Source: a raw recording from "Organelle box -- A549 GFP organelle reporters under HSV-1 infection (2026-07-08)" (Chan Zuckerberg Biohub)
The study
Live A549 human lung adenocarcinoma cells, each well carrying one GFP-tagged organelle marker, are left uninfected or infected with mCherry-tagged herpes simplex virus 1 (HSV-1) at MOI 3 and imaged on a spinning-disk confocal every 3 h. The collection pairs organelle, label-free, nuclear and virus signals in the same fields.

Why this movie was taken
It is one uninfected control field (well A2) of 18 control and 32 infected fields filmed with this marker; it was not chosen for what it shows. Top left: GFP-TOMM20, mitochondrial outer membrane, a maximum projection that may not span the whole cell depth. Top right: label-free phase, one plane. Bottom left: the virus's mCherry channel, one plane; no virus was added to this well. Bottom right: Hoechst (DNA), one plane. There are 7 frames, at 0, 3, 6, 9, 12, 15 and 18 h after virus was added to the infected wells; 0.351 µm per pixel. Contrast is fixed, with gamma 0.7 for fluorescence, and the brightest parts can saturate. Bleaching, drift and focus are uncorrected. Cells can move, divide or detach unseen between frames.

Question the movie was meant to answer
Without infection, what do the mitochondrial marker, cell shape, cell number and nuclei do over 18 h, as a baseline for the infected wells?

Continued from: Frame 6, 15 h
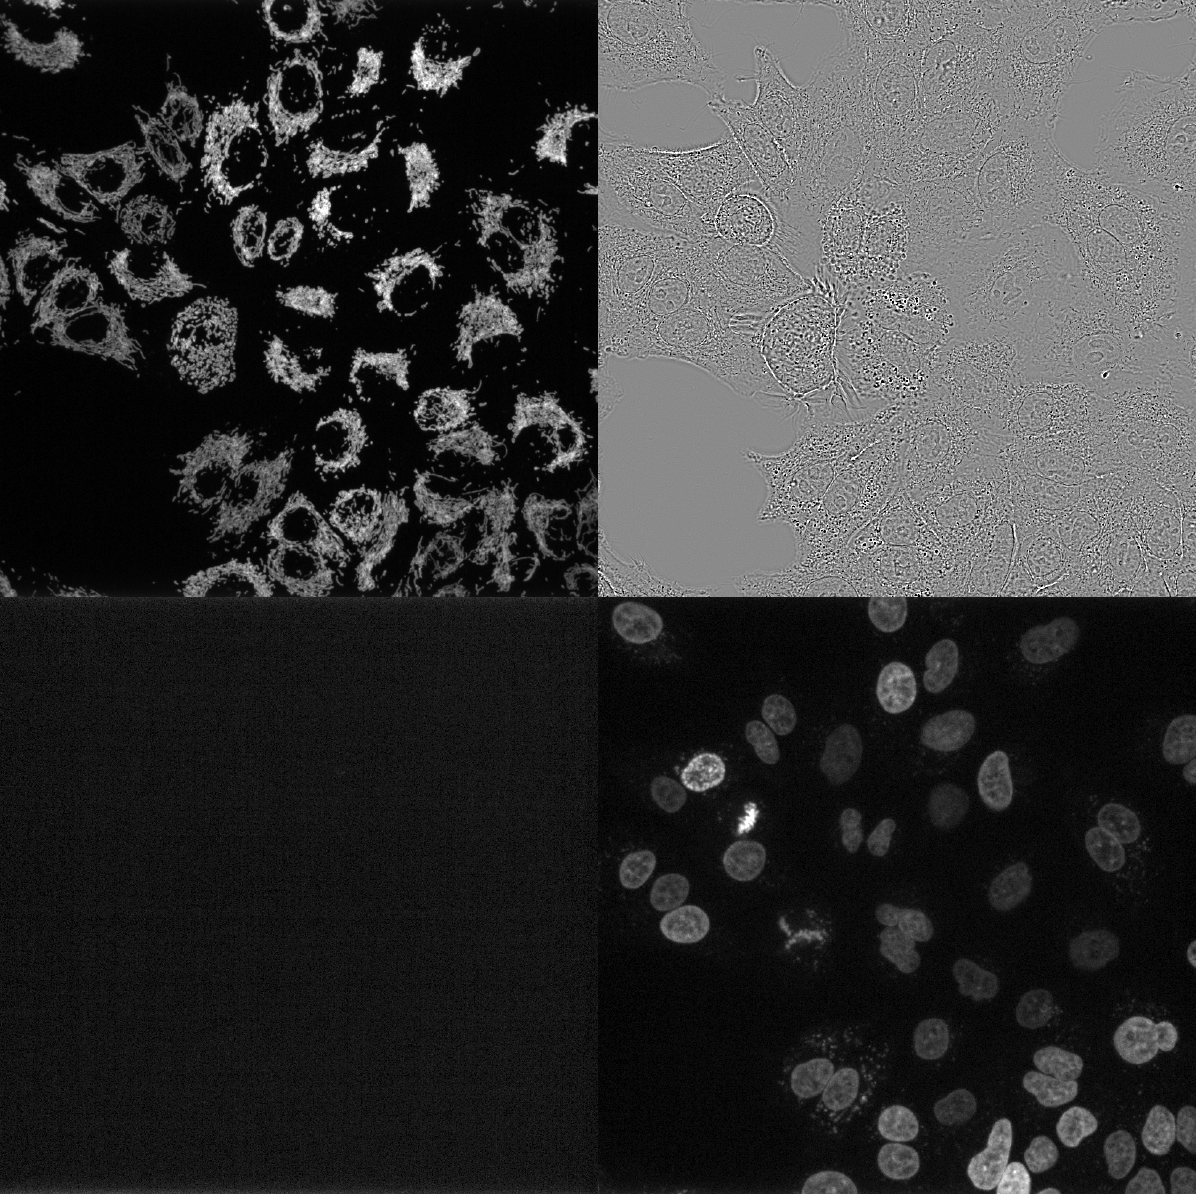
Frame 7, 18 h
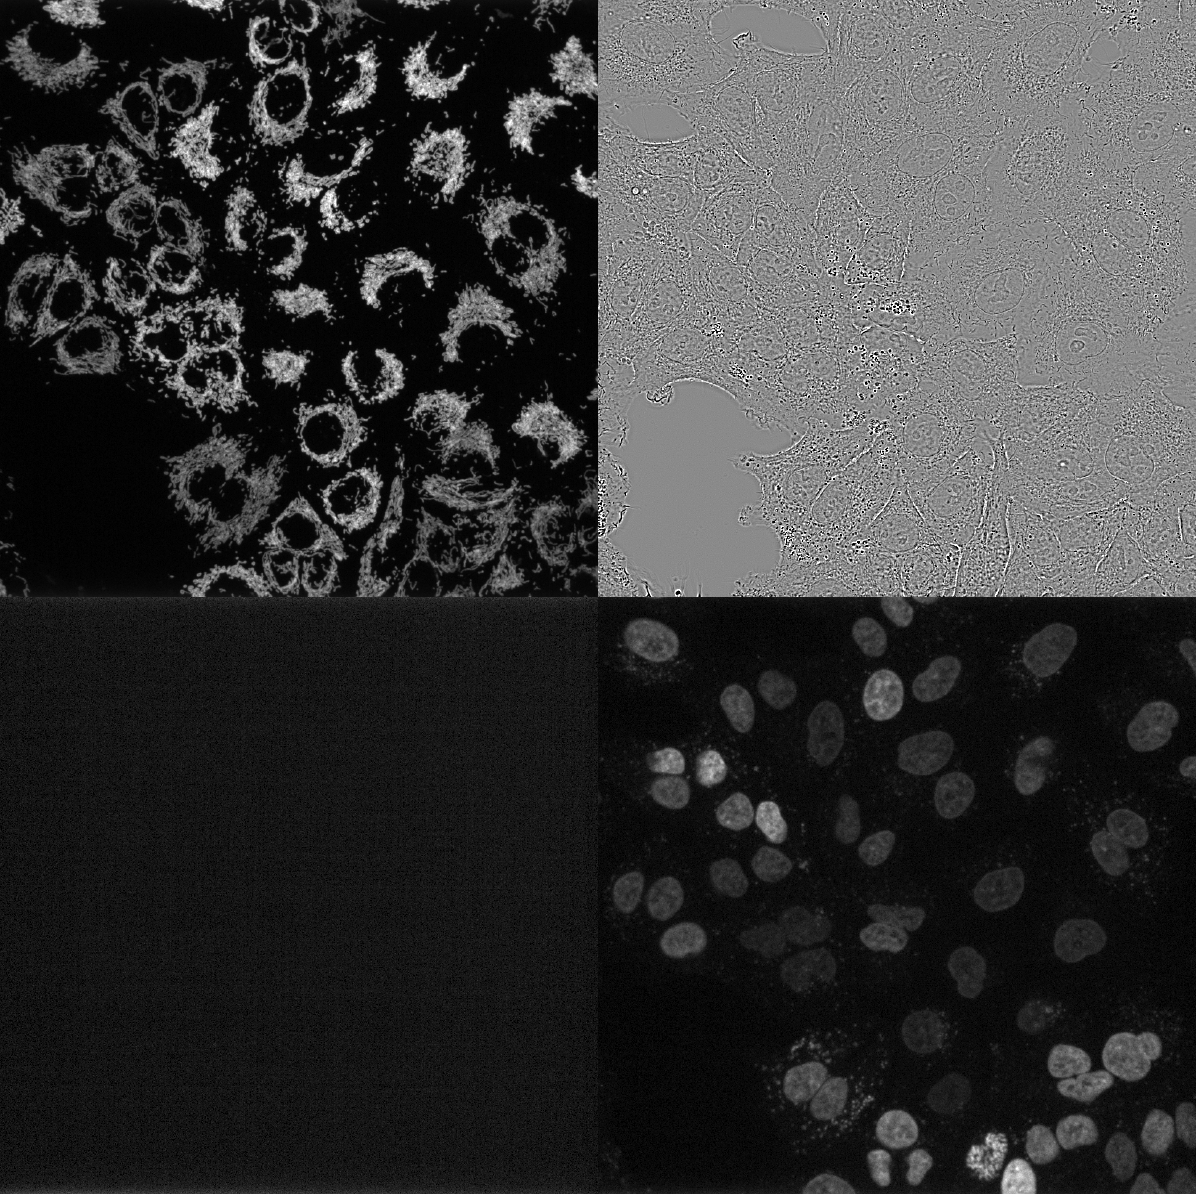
The uninfected cells have completed mitosis and are respreading. The metaphase and prophase cells of 15 h have each given way to two nuclei, and a neighbour divided unseen. The metaphase cell's loosely spread threads now run closely around both daughter nuclei, some as long branched threads across the nuclear area. The perinuclear arrangement is thus rebuilt within 3 h. Mitochondrial fusion may help lengthen the threads, but they were never fully fragmented, so regathering around the new nuclei could account for much of the change.

The multinucleate cell has respread with three dim, lobed nuclei, which fits multipolar segregation, although how many cells they occupy is unclear. Mitochondria encircle the nuclei but remain mostly short rods. Short rods were already present in this cell before mitosis, so they are probably its usual form rather than a slow recovery.

Near the sheet's lower edge, another cell has divided. Beside it chromatin has condensed in a still-elongated cell whose mitochondria are densely packed and still include threads, so here too condensation does not wait for network breakup.

Spreading, proliferation and some entry from outside the field have shrunk the open substrate to a few gaps. With mCherry at background, the baseline is a growing sheet in which mitosis loosens and redistributes mitochondria, with varying amounts of breakup, and interphase arrangements return within hours.

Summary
Uninfected A549 cells link mitochondrial position and shape to spreading and cell cycle. Spread interphase cells hold TOMM20-labelled mitochondria in rings, caps or crescents around the nucleus, with threads running into their extensions, probably along microtubules. These arrangements kept changing in both directions: crescents opened into rings between 0 and 9 h, and some rings became one-sided.

Division drove the clearest changes. By 6 and 9 h, large nuclei had been replaced by smaller, dimmer pairs, each with a share of mitochondria. At 12 h, two fresh daughters carried rosettes with nearly equal TOMM20 signal. At 15 h, a metaphase-like cell held loosely spread, still threadlike mitochondria, while the multinucleate cell, also in mitosis, held mostly short rods and dots. By 18 h, the metaphase-like cell's daughters had threads close around their nuclei, and the multinucleate cell had three dim nuclei and mostly short rods, a form it already showed before mitosis. Mitotic Drp1 fission followed by fusion may contribute, but neither was measured and complete fragmentation was not seen in the metaphase-like cell. The cells filled most of the open substrate.

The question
The movie answers this clearly in kind and partly in amount. Without virus, mitochondria stay largely perinuclear but move between rings and crescents (0, 6, 9 h), as threads in most cells and short rods in some large ones. Mitosis spreads them through a rounded cell, with variable breakup (15 h), and perinuclear order returns by 18 h. Short rods, compact caps and rounded cells are therefore not by themselves signs of infection. Cells stay mostly flat and spread, rounding when they divide. Nuclei in view rise from roughly 35 to nearly 60, including some entering at the borders. Daughter nuclei are smaller and dimmer, and no widespread loss of cells appears. mCherry stays at background. One field at 3 h intervals cannot give division rates or rule out a few unseen deaths. Hoechst signal falls even in a binucleate cell that never divides, so nuclear dimming alone does not show division; focus and projection depth also limit intensity comparisons.

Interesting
1. Chromatin condensation does not wait for mitochondrial breakup: cells with condensing chromatin kept threads at 6, 15 and 18 h, and a metaphase-like cell still had threads several µm long at 15 h. Mitochondria are usually described as fragmented by metaphase (PMC8595210), so fission in these cells may be late, mild or variable. Confidence is moderate, from four cells. Minute-scale imaging in three dimensions with a chromatin marker and Drp1 inhibition would test it.

2. Cells with several nuclei behave differently. The trinucleate cell entered mitosis at 15 h and again showed three nuclei at 18 h, while an apparently binucleate cell kept paired nuclei inside shared mitochondria throughout. This could mean multipolar division in one and arrest or slow cycling in the other. The nuclear outcomes are clear, the causes uncertain. Membrane, centrosome and cell-cycle reporters would separate them.

3. Cytoplasmic Hoechst specks, strongest in two neighbouring cells at first, surround more nuclei by 15 to 18 h. They show no more TOMM20 signal than the cytoplasm a micrometre or more away, which argues against mitochondrial DNA, although Hoechst is one plane and TOMM20 a projection. Dye accumulating in lysosomes is a likelier guess, with low confidence. Lysosome and mitochondrial DNA labels, plus a later-stained control, would decide.

